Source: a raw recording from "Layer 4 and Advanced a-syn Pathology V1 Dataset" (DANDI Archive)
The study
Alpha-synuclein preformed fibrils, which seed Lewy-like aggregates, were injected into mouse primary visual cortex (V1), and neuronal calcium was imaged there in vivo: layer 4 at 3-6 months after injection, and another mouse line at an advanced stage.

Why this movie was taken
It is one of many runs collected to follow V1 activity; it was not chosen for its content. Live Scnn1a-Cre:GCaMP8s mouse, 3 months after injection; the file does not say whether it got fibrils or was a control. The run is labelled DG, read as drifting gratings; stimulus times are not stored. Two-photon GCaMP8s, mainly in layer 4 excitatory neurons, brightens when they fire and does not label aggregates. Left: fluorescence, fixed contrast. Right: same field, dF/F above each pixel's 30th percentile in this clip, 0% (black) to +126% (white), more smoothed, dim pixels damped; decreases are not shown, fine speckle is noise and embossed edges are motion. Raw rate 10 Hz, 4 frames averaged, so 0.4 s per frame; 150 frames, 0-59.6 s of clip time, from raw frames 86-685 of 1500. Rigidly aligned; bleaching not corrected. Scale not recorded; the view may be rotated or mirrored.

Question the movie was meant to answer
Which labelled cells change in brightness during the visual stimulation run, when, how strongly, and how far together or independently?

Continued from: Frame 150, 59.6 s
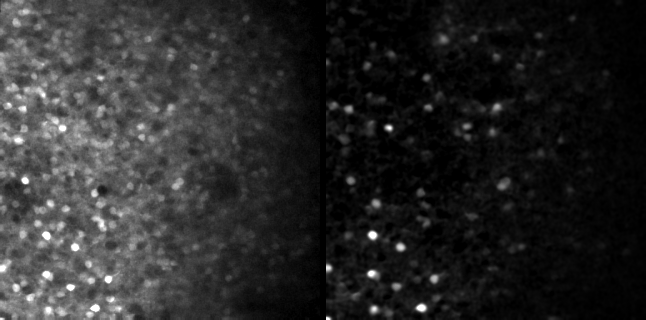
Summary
In mouse V1, layer 4 excitatory neurons receive thalamic and recurrent input. Spiking admits calcium that brightens GCaMP8s, and clearance then dims it. Here a small, changing subset of labelled somata was active while most stayed near baseline.

About fifty cells were active in the first 3 s, on neuropil raised by 20% or more. From 4 to 6 s both fell away, and by 13.2 s only about ten cells stood out, two of them from the first set. Single neurons then took turns. A mid-field cell rose at 14.8-15.2 s and a lower-field cell at 16.4 s, and another lower-field cell stayed bright from about 27 to 32 s, probably through repeated spiking. A further group formed around 31.2 s. From 52.0 to 59.6 s a larger set joined stepwise, with some members sustained.

Shared neuropil activity rose and ebbed repeatedly, peaking near 15, 27, 31, 35, 37, 40, 43.6, 47, 51, 52.5 and 55 s, usually with many somata still dark. Small tissue movements (mainly 4-21 and 30-39 s) blur single cells. A focus or optical change may exaggerate some falls, which reach the flank in proportion.

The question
The movie answers this partly. It shows clearly that scattered cells brighten from near baseline to the top of the scale. That means at least +126%, since stronger peaks are clipped. Episodes last from about a second to several seconds.

Somata act mostly independently: among the 66 strongest cells after 10 s, the median pairwise correlation is about 0.27, and 0.10 once local background is removed. Groups still share slow changes, such as the rise at 0.8 s and the recruitment at 52.0-55.6 s. The neuropil supplies the shared component.

That component repeats about every 4.0 s, most clearly after 20 s. Another grating run from this mouse also shows a 4.0 s rhythm; its spontaneous run, two months later, does not. This suggests that the gratings pace the neuropil. In layer 2/3 of V1, neuropil follows drifting gratings more reliably than single cells do (PMC5519560). Stimulus times are not stored, so single responses cannot be assigned, nor can effects of synuclein pathology be judged. Decreases below baseline are hidden.

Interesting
1. Some neurons return in new company. The lower-field cell bright at 29.6 s is bright again at 59.6 s, and of two neighbours bright together at 0.0 s, only one stands out at 43.6 s. Such cells may share some inputs but not all. I am fairly sure of the recurrence, unsure of the cause. Test: align traces to grating direction over all 1500 frames.

2. Neuropil activity repeatedly began in the lower middle field (26.4, 39.6, 43.2 s), but in the upper middle field at 50.4 s. This could be retinotopic thalamic input or local recurrent activity. I am fairly sure it is regional. Test: map retinotopy, image labelled thalamic axons, and check the 4 s rhythm against stimulus times.

3. Several somata in the brighter half are bright in raw fluorescence at 13.2, 29.6, 43.6 and 59.6 s yet rarely rise above about 25%, although other equally bright cells respond strongly. They may express more sensor, or hold raised calcium that the baseline hides. I am unsure which. Test: add a calcium-independent label or lifetime imaging, then stain for phosphorylated alpha-synuclein.

